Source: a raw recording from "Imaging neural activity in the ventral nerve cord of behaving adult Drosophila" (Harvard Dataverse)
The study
The authors open the dorsal thorax of adult flies, removing flight muscle and part of the gut, to image nerve cord and neck connective neurons by two-photon microscopy while the tethered fly moves its legs on an air-supported ball.

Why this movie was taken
It is one whole trial of many, recorded to assess the functional properties of DNa01, a pair of descending neurons (brain to nerve cord). Female, DNa01 split-GAL4 (SS00731) > GCaMP6s, tdTomato. Left: x-z cross-section of the neck connective, 0.166 µm/px horizontally, vertical is depth (scale unknown). Cyan is GCaMP6s (calcium), red is tdTomato (activity-independent), white is both; cyan rising relative to red reports calcium, while shifts or changes shared by both suggest tissue motion. Spots are not individually identified and may include other axons; the fly's left/right is unrecorded. Right: simultaneous infrared side view, one snapshot per frame; yellow is a computed tint on pixels that moved during that frame. It is black where video is missing (video covers 0.7-233.5 s). 350 frames, 0.669 s apart, 0-233.5 s, each a smoothed mean of 2 scans, fixed contrast per channel, no motion correction added. Steps and walking direction are not resolved. No air puff was detected; behaviour is spontaneous.

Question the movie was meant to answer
Does the GCaMP6s signal in these axons change relative to tdTomato, alike or differently between spots, and does any change relate to the fly's behaviour?

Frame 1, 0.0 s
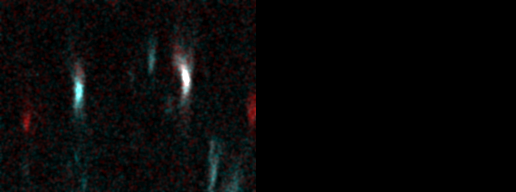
The neck connective is seen in cross-section, carrying axons from the brain to the nerve cord. The DNa01 pair has one neuron per side of the brain, and each sends an axon through the neck to all three leg neuromeres. Spikes that travel down such an axon probably open voltage-gated calcium channels, and GCaMP6s brightens as it binds the calcium, fading over a second or more, so it reports bouts of firing rather than single spikes. tdTomato fills the same axons regardless of activity. In other work DNa01 firing predicts sustained, low-gain steering during walking (PMC12279373), so a difference between the two sides could matter as much as a shared rise.

Two bright profiles about 18 µm apart are probably the DNa01 pair, stretched in depth by the optics. In one, GCaMP6s outweighs tdTomato through its core; in the other, beside a fainter GCaMP6s-weighted profile, both are strong. That may reflect higher calcium in the first axon, but unequal expression would look the same, and both cores reach display saturation, so only change over time can decide. Lateral profiles with mostly tdTomato signal and deeper faint ones remain unidentified; this driver line also labels some ascending neurons, and sometimes two descending neurons per side (PMC12279373). Behaviour is unknown until the video begins.

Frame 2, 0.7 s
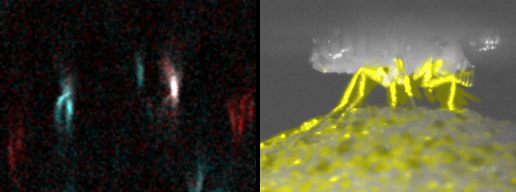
The fly is active as the video opens: its legs changed position during this frame and the ball surface moved with them, so it is probably walking, though neither steps nor direction can be read.

The neck connective moved too. The two presumed DNa01 axons, the fainter profile between them and the lateral tdTomato-weighted profiles all shifted sideways together by about 1.5-2 µm and also moved deeper. Such a shared displacement points to the whole connective being pulled, probably by leg, neck or gut movement transmitted through the opened thorax. The first axon now appears as two strands, and the lateral tdTomato profiles are also split. Because the activity-independent marker splits as well, this is most likely motion within or between the two averaged scans, not axon branching.

The first axon's GCaMP6s looks dimmer, but smearing spreads the same signal over more area, and its balance against tdTomato has not fallen, so this does not show falling calcium. In the second axon both markers remain strong; a slight tilt toward tdTomato in this one frame is too small and brief to read as a change.

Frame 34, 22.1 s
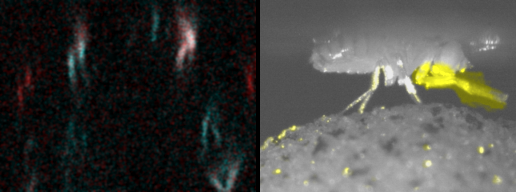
Calcium in both presumed DNa01 axons rises and dips while the fly walks with short interruptions, and then the fly stops. In the first axon the GCaMP6s excess over tdTomato halves between about 3 and 5 s, returns briefly near 11 s, is lost at 15.4 s and is back by 18.7 s. The second is balanced until about 11 s, becomes clearly tdTomato-weighted at 15.4 s and partly recovers by 17-21 s. Both axons reach a low at 15.4 s and recover together, which suggests some shared drive, although the early decline was confined to the first. The dip at 15.4 s is not a simple stop: the ball slowed at 11.4-12.7 s and was moving again by then, so slow indicator kinetics or a change in how the fly walked could account for it.

At 22.1 s the ball is almost still, the middle and hind legs stand, and one leg pair sweeps out beyond the body. These are probably forelegs being rubbed together in grooming, since the long banded end opposite looks like abdomen. Both axons have begun to lose GCaMP6s.

The connective keeps shifting and doubling in both markers, and it lies much shallower as the forelegs sweep. The deeper GCaMP6s profiles now visible were probably carried into view, not newly activated.

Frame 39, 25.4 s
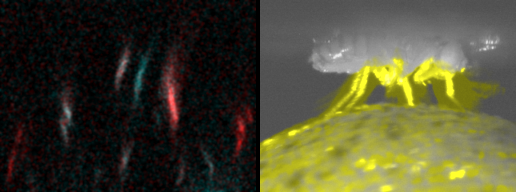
The fly keeps moving its forelegs off a still ball until about 24.8 s, probably grooming. It then abruptly puts all its legs into motion and the ball moves strongly, so locomotion has probably resumed.

Both presumed DNa01 axons lose GCaMP6s relative to tdTomato steadily from the moment the ball stops, at about 22 s, until 24.8 s. The second goes from mildly to strongly tdTomato-weighted, and the first loses its GCaMP6s excess and becomes slightly tdTomato-weighted; each roughly halves its ratio in under 3 s. The neighbouring small profile stays GCaMP6s-weighted, which argues against a general loss of GCaMP6s detection. Firing has probably eased in both as walking stopped, with the slow fade of the indicator spreading the loss over seconds. Moving the forelegs alone does not keep calcium up. In the first frame of renewed walking the first axon is only slightly higher and the second unchanged, though indicator lag could hide a rise.

A deep GCaMP6s-weighted profile brightens until 24.8 s, from activity or motion into view. It is gone at 25.4 s, when the connective shifts sideways and deeper, probably carrying it out of view.

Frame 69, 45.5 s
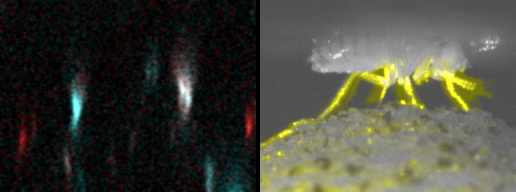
Calcium has probably risen again in both presumed DNa01 axons as walking resumes, but not in step. The first axon regains a clear GCaMP6s excess by 26.1 s, within about a second of renewed leg and ball movement, while the second is still strongly tdTomato-weighted. The second follows over 26.8-28.1 s and is balanced by 30-31 s. The first meanwhile slips back toward balance at 31-33 s, then climbs to a strong excess that lasts from about 35 s; the second dips slightly near 33 s and is balanced again from about 40 s. The lateral profiles stay tdTomato-weighted and the small middle profile does not brighten, so neither motion nor a general gain in GCaMP6s detection explains the rise well.

The fall was shared and the recovery is staggered, which suggests common drive with walking plus some drive particular to each side. Steering could produce such a difference, but direction is unreadable. The first rise comes too soon after movement onset to say which led.

At 45.5 s the ball slows for a single frame between frames of strong movement, with all the legs still moving. Calcium stays high, as expected from a slow indicator over so short a lapse.

The deep GCaMP6s-weighted profiles reappear as the connective shifts back, so they were probably carried into view.

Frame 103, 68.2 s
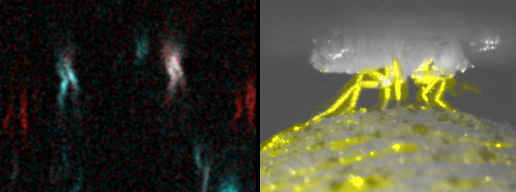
The second presumed DNa01 axon probably loses and regains some calcium while the first stays high, so the pair, which had risen with walking, now changes unequally. The second slips from balanced to tdTomato-weighted at 49.5 s, is nearly balanced at 53-54 s, drifts down to its lowest near 64 s, and is balanced again at 65.6-66.2 s before easing at 68.2 s. The first is GCaMP6s-weighted throughout and strongest at about 56-64 s, just as the second declines. Opposite drifts of this kind fit the seesaw drive reported for steering descending neurons in other work (PMC12279373), but they are modest here. At 64.2 s both axons are compact, so smearing does not easily explain the difference.

The fly keeps walking throughout. The ball slows only briefly, at 48.8, 60.9-61.5 and 67.6 s, while the legs keep moving, and neither axon shows a large fall. Unequal drive could accompany turning, but direction is unreadable.

At 68.2 s the connective is displaced sideways by about 2 µm or less and lies shallower, carrying both axons and the middle profile together.

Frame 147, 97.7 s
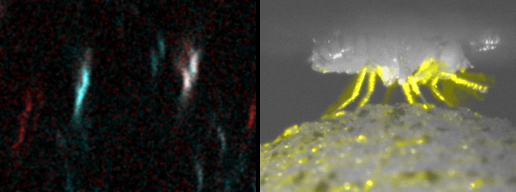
Calcium probably dips modestly in both presumed DNa01 axons after the fly twice interrupts its walking, then recovers. The second axon reaches balance by 78.3 s with the first well in GCaMP6s excess. The ball then almost stops at 78.9-79.6 s while the forelegs sweep out, and again for one frame at 82.3 s. The second becomes tdTomato-weighted by 80-81 s, and the first loses much of its excess by 83.6-84.3 s. Through uninterrupted vigorous movement from 84 s the first climbs back to its strongest level by about 90 s, while the second returns close to balance from 86 s, so the decline was not lasting.

The low values at 83-84 s, when the ball is moving again, therefore need not mean that calcium ignores locomotion. They follow short halts by one to two seconds, as expected from a slow indicator. Equally, the high signal at 97.7 s coincides with a momentary slowing in which all the legs still move, after more than ten seconds of vigorous walking.

Tissue posture is an unlikely cause of the dip: the connective lies shallow at 83.0 s, but it was just as shallow at 65.6 s with the second axon balanced.

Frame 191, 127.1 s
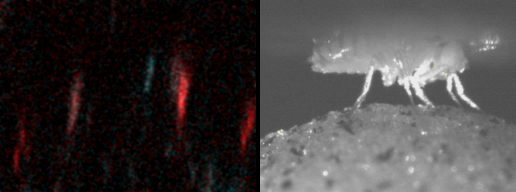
Calcium has probably fallen sharply in both presumed DNa01 axons as the fly stops walking and comes to rest. Before that the pair diverged: over 101-109 s, during mostly vigorous movement, the second axon fell to clearly tdTomato-weighted while the first kept a strong GCaMP6s excess, which fits unequal drive. A halt at 110.4-111.7 s was followed by lower GCaMP6s in the first axon and a smaller dip in the second, and both had recovered by 117.7 s.

The ball stops at 118.4 s and the forelegs sweep out beyond the body, probably grooming. Both axons are still high then, and lose GCaMP6s over the next four seconds, roughly halving in about three. The loss thus follows the stop, and easing of firing as walking ends plus slow indicator decay would explain it. By 122.4 s both are low, and at 127.1 s the fly stands motionless, the second axon strongly tdTomato-weighted and the first dimmer in GCaMP6s and more mildly so.

Smearing cannot explain this, since both profiles are compact at 127.1 s. The middle profile keeps its GCaMP6s signal, and at 102.4 s the first axon was similarly deep yet GCaMP6s-rich. The axons still differ at rest, so unequal expression probably explains part of their standing difference.

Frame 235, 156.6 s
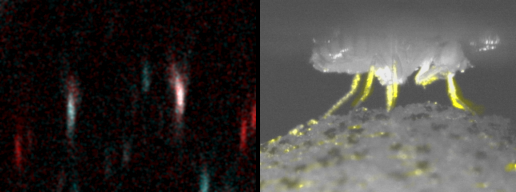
Calcium has probably risen again in both presumed DNa01 axons as the fly leaves rest, but the first axon leads by several seconds. After a burst of leg and ball movement at 127.8 s the first returns to near balance within a second and holds there until 131.8 s, while mainly the hind legs move, the abdomen tip flexes and the ball hardly turns. The second stays as strongly tdTomato-weighted as at rest. Only after the ball starts moving strongly, at 131.1 s, does the first gain a clear GCaMP6s excess (132.5-133.1 s) and the second begin to rise, partly recovered by 133.8 s. Both markers double as the connective moves, but the lateral profiles stay tdTomato-weighted and the middle profile does not brighten, arguing against a detection artefact.

The pair then diverges. The second rises to about 142 s as the first declines, and at 146.5 s the first is GCaMP6s-weighted with the second tdTomato-weighted. By 156.6 s the first has dropped back to about balance while the second has risen, before the ball finally stops. Both are fairly compact at these last two times, so partly independent drive gains support, perhaps from steering, which is unreadable. The ball's brief pause at 156.6 s is too short for the second axon's high signal to have faded.

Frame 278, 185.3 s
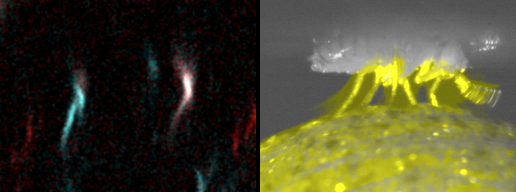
Calcium has probably fallen in both presumed DNa01 axons during another pause, then returned at different times in each. The first was already declining; the second holds until the ball stops at 157.9 s and the forelegs sweep, then drops. By 161.2 s the fly stands still, the first axon has lost its GCaMP6s excess and both are clearly tdTomato-weighted. Both profiles are compact and the middle one keeps its GCaMP6s, so this supports the shared fall seen at 127.1 s.

Movement resumes at 162.6 s. The first axon regains balance or more from 164.6 s, while the second recovers only partly. A second stop, at 175.3-176.6 s with the legs standing, is again followed by a fall: the first axon is still GCaMP6s-rich at 176.0 s but below balance by 178 s, so its high value during the pause was lag, not an exception. This time the second recovers first, reaching balance by 179.3 s while the first stays low until about 181 s and is strongly GCaMP6s-weighted only by 185.3 s, with both high during strong movement. The order of recovery is therefore not fixed, which strengthens the case for partly independent drive, perhaps related to turning, which remains unreadable. Large tissue shifts over 171-181 s are a caution.

The extra profile beside the middle one at 161.2 s carries both markers, so it was probably moved into view.

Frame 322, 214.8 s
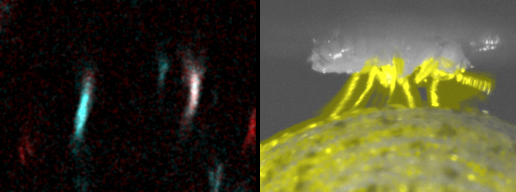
Calcium probably stays elevated in both presumed DNa01 axons through a stretch in which the fly walks almost without a break, with none of the sharp paired falls seen at 127.1 and 161.2 s. This fits a link between the pair's activity and active bouts.

The one clear lapse is small and shared. The ball slows for a frame at 193.3 s, and over the next few seconds both axons lose some GCaMP6s: the second is lowest at 194-195 s and the first palest at about 196 s, still in excess. Both recover by 199-200 s as movement continues, the usual lagged pattern on a smaller scale.

Other changes remain within the high state. The second axon is balanced at about 200-201 s, slightly tdTomato-weighted at 205-206 s and at 210.1 s, when it is split, and nearly balanced again by 213-215 s. The first is near its strongest at 206-207 s, as the second dips, and is strong and compact at 214.8 s. These swings are too modest to show independent drive, and both axons reach saturation in some frames.

The small deep profile carrying both markers at 195.4 and 200.0 s was probably shifted into view.

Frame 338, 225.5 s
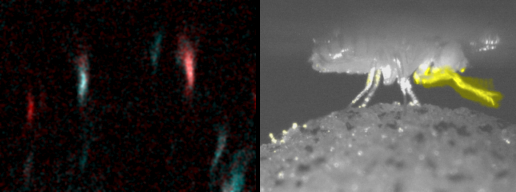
Calcium has probably fallen again in both presumed DNa01 axons as the fly's walking breaks up and ends in a stand with the forelegs sweeping. Through 218.8 s the first axon is strongly GCaMP6s-weighted and the second balanced. The steepest loss comes with the first interruption: the ball slows at 219.4 s and the fly is motionless for a frame at 220.8 s, by when the second is clearly tdTomato-weighted, and the first loses about half its excess by 222.8 s. A few seconds of renewed movement bring the first partly back by 224.1 s but do not restore the second.

The ball stops again by 224.8 s, and at 225.5 s the second is strongly tdTomato-weighted while the first keeps only a modest GCaMP6s excess. Both profiles are then compact, the middle one keeps its GCaMP6s, and the first lies about as deep as at 220.1 s, so smearing or depth explains this poorly. Foreleg sweeping, probably grooming, thus does not by itself keep calcium high, as in the sweeps after 22 and 118 s. The deep GCaMP6s-rich patch now in view was probably shifted there as the connective moved shallower.

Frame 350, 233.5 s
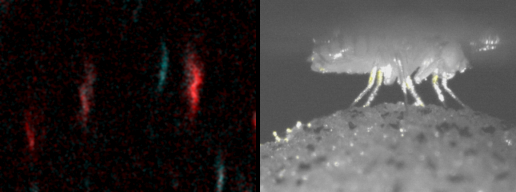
Calcium has probably fallen further in both presumed DNa01 axons as the fly settles into quiet standing. The forelegs are back on the ball by 226.8 s, make small adjustments until about 228 s, and then stay nearly still. The first axon goes from a modest GCaMP6s excess to about balanced by 226.8 s and clearly tdTomato-weighted by 228.8 s, while the second becomes more purely tdTomato-weighted. This gradual loss, lasting several seconds after the ball stopped, fits slow indicator decay plus tapering firing; the two cannot be separated.

The middle profile keeps its GCaMP6s, arguing against a detection loss. With the rests at 127.1 and 161.2 s and the shorter stop at 176.0 s, this strengthens the link between the pair's calcium and active bouts. In other work DNa01 is hyperpolarized when a walking fly briefly stops (PMC12279373), which would produce such falls. It does not show what the axons command.

The connective still jumps deeper at 232.2 s and returns while the legs stand nearly still, so leg movement is not its only source; gut or neck movement may contribute. The two-marker profile beside the middle one appears only during such shifts.

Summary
DNa01 neurons carry brain commands down the neck to the nerve cord. Firing admits calcium, which GCaMP6s reports with a lag; tdTomato marks the axons regardless of activity. Two profiles about 18 µm apart are presumed to be the DNa01 pair.

Both axons held high GCaMP6s relative to tdTomato in walking bouts and lost it after the ball stopped: over 22-24.8 s, 118.4-127.1 s, 157.9-161.9 s and 224.8-233.5 s. Shorter halts near 79-82, 110-112, 176 and 221 s were followed by smaller or briefer falls. Recovery began within seconds of renewed movement but was staggered: the first axon led at 26, 128-133 and 164.6 s, the second at 179 s. During walking the second also fell alone at 101-109 and 146.5 s. The connective repeatedly shifted, carrying other profiles into and out of view.

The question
The movie answers this partly. GCaMP6s does change relative to tdTomato in both presumed DNa01 axons. The large changes are mostly shared: both are low at 24.8, 127.1, 161.2 and 233.5 s and high at 97.7 and 185.3 s. The middle profile keeps its GCaMP6s and the lateral ones stay tdTomato-weighted, so motion explains this poorly. Both ratios follow ball movement with a lag, best matched at about 1.3 s (correlation about 0.7). Two other trials of this fly show the same association at about 1.3-2 s. This lag accounts for high signal in brief slowings (97.7, 176.0 s) and low signal as movement resumes (25.4 s). Unequal changes on top, as at 101-109, 128-133 and 178-181 s, suggest partly independent drive. Whether firing leads movement, whether the differences reflect turning, and causation remain unresolved.

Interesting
1. The axons recover at different times, and the order is not fixed: the first led after three stops, the second at 179 s. In another trial of this fly either axon could stay high through a rest while the other fell. Separate drive to each side is therefore likely, perhaps steering, which DNa01 predicts in other work (PMC12279373). Confidence is moderate for the difference and low for steering. Motion-corrected ratios compared with ball rotation, with sides known, would test it.

2. Calcium fell during foreleg sweeping on a still ball (22-24.8, 118-121, 158-160 and 224.8-226 s) much as it did in quiet standing, so the pair may be recruited for locomotion more than for general leg use. Confidence is moderate, because slow decay hides weak firing. In one exception, at 128-131 s, the first axon partly recovered while mainly the hind legs moved. Scored leg tracking, with indicator decay modelled, could separate the behaviours.

3. The connective moved at 232.2 s while the legs were nearly still, so gut or neck movement may pull it; it also lay shallower during most foreleg sweeps. I am confident of the displacement but unsure of its source. Imaging gut and neck simultaneously, or immobilising each in turn, would test this.

